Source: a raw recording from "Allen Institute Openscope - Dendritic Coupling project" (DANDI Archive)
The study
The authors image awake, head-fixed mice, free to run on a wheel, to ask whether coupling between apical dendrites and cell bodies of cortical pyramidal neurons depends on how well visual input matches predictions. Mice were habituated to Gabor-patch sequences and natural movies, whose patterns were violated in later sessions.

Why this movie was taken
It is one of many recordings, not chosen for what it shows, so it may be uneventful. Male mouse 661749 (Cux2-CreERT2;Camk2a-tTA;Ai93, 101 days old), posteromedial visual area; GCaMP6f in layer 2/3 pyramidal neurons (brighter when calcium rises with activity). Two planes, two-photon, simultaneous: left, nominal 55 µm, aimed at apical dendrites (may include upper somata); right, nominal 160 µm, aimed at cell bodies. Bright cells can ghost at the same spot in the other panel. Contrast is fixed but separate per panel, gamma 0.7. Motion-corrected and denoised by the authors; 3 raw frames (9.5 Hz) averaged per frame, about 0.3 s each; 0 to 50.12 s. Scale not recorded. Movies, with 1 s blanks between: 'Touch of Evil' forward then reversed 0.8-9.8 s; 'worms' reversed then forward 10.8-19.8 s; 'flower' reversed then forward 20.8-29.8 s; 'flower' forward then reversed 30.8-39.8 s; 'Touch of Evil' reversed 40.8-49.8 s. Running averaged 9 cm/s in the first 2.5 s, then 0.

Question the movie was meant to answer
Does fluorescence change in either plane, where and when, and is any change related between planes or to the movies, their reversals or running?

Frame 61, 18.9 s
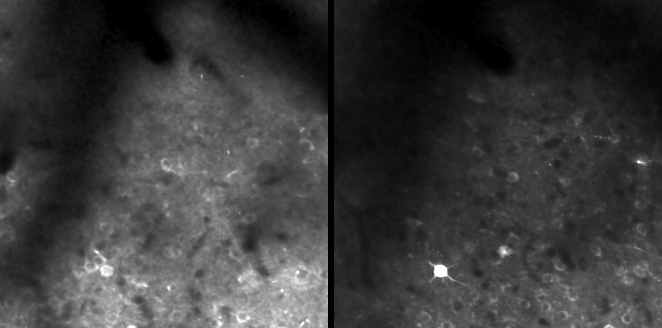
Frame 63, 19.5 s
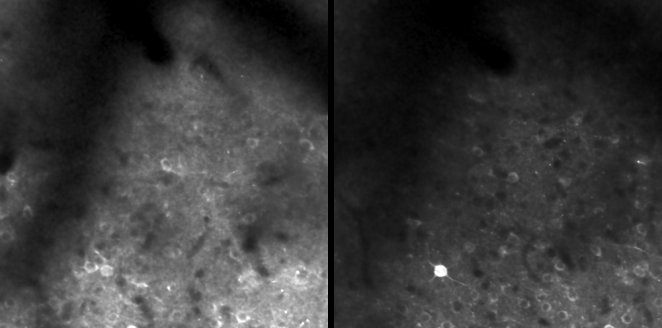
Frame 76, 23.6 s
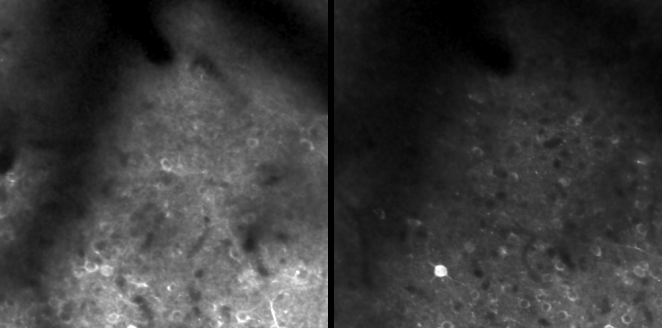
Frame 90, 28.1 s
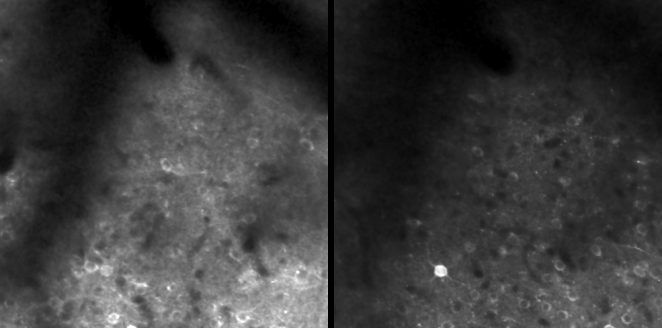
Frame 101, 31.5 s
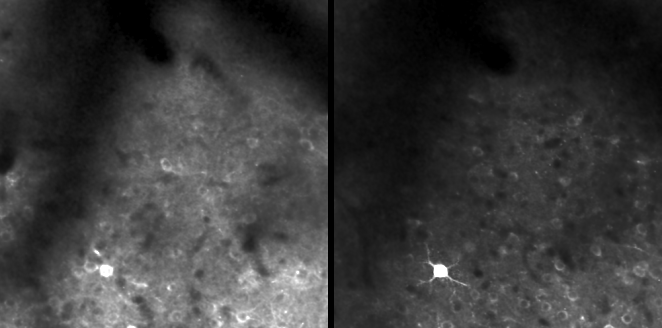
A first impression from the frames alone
One upper layer 2 cell fires only about 4 s into forward-playing half-clips. The notes treat this cell's firing as irregular. Taken against the stimulus schedule, with the switch at mid-clip, its three events share a phase. It rises from 18.9 s in forward 'worms', from 29.0 s in forward 'flower' and from 34.7 s in the next forward 'flower'. Each peak falls about 3.9 to 4.3 s after forward play presumably began, and no event is noted in a reversed half. For 'flower' this could be content tuning if both forward halves show the same images. The added 'worms' event suggests elapsed time, an approaching change or direction of play instead. Forward 'Touch of Evil' brought no such event, three events are few, and the pattern was found afterwards.

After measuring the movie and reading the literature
Neuron's forward-movie timing is not established
One neuron lit up in three of four forward-playing movie halves at a similar moment, but it also lit up in one of six reversed halves, and one 50-second excerpt is too short to tell a link with forward play from coincidence.

The claim concerns one neuron in the shallow plane, beyond the large vessel, said to fire only about 4 s into forward-playing half-clips. The test that would settle it, the whole-session trace against the real stimulus frame table, could not be run.

What is seen: a ring-shaped soma brightens against a flat surround, with no transient at the matching spot of the deep plane. Main peaks fall at 19.23, 29.63 and 34.99 s, that is 3.9-4.3 s after the presumed start of forward play. The timing was read correctly.

'Only' is wrong. The signal rises again to a peak at 36.57 s, 1.3 s into reversed 'flower', across the whole soma and unlike the decay of event 2. It may be an after-burst, but it is in a reversed half. Forward 'Touch of Evil' gave nothing. The count is 3 of 4 forward halves and 1 of 6 reversed halves (p = 0.12).

How unusual is the alignment? Keeping the cell's intervals and sliding them gives three forward hits in 8% of shifts. Treating peak times as independent makes it rarer, and this speaks against coincidence: over the 10 independent groups with at least three peaks, a match is expected in 2.9% of movies for forward halves with stray events allowed, and 15% for either direction. If the stray event is set aside as an after-burst, the figures fall to 0.075% and 1.15%. The rule was chosen after seeing the cell, so this is a lead, not a result.

Across other cells there is no consistent support. Forward-only or phase-tight cells are not clearly in excess in this or three other natural-movie recordings. Two of four recordings have more peaks per forward half, one has fewer and one is about equal.

Whether the two 'flower' events met the same pictures is unknown. The two forward 'flower' halves share no population pattern (r = -0.06), while two matching 'Touch of Evil' halves do (+0.43). But opposite-direction 'flower' first halves also reach +0.43, so this control is imperfect.

The best account is sparse firing, perhaps with scene tuning. Such timed episodes are known in V1 (PMC8397750) and movie-fields in AM-PM (PMC10619982). Cause is untested, nothing wider than this one cell is claimed, and the 50 s excerpt is the main limit. I put a true forward-time cell at 7%.

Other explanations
(1) Forward-direction or elapsed-forward-time cell: about 7%. For: three peaks at 3.9-4.3 s and the independent-times test above. Against: the 36.57 s event, silent forward Touch of Evil, no consistent population counterpart in 4 recordings.
(2) Scene tuning: about 25%. For: movie-locked population activity exists here (two reversed second halves of Touch of Evil, r = +0.43 at zero lag, +0.01 time-flipped). The two forward flower halves share no pattern (r = -0.06), so they may have shown different parts of the clip (inference). Caution: reversed-first and forward-first flower halves also correlate at +0.43, partly through ROIs on one dendrite, so this control is not specific to same content.
(3) Anticipating the switch or clip end: about 3%. Rise at 34.67 s precedes the 35.3 s switch; other switches and ends are silent, but 19.23 and 29.63 s do precede clip ends.
(4) Crosstalk, motion or processing producing the peaks: under 2% (ring soma, flat surround, no matching transient in the deep plane).
(5) Arousal or network coactivation: about 3% as sole cause, untested; running was 0, pupil unavailable. A deep ROI (y 251, x 170) peaks at 18.9, 29.0, 35.0 s and also at 45.7 s in a reversed half.

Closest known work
PMC8397750 (opened at passages), nearest: mouse V1 cells respond to a repeated natural movie in sparse, precisely timed episodes of variable gain. Same: brief events of variable size. Differs: V1, repeats of one clip, no reversed halves. PMC10619982 (opened at passages): 97% of thalamo-cortical cells (LGN, V1, AM-PM) are movie-tuned, visual cells with more than 5 movie-fields; selectivity survives scrambling in visual cortex. Differs: electrophysiology, scrambled not reversed. PMC10860604 (opened at passages): other stimuli and area. PMC10192216: not opened. Left as new: nothing established; a forward-time cell would be new but is unproven.

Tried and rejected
Processing: averaging 3 raw frames limits timing to about 0.3 s, which cannot move a peak between halves except at 34.99-35.30 s, where the plateau touches the switch. Slow pedestals starting about 3 s before two peaks (16.3, 26.2 s) may be temporal leakage from the authors' denoiser; untested, raw undenoised frames not available, and method searches did not find its paper. The 50 s excerpt is the main limit: it holds only 4 forward halves and could itself create the alignment.
Other measurements: peaks per half in main are 11.2 forward against 8.0 reversed; other3 14.2 against 7.8; other2 40.1 against 49.7; other6 2.2 against 2.0, so two of four lean forward. The last 0.9 s of halves (20% expected) holds 27% of forward and 27% of reversed peaks in main, 16/18% in other2, 34/26% in other3, 1 of 11 and 0 of 10 in other6. All-forward cells with at least 2 peaks in other3: 15 against 7.65 expected, p 0.16; all-reversed cells with at least 3: 2 against 0.17, p 0.04, uncorrected.
Repeated frames: none. Same cell in other sessions: not found.

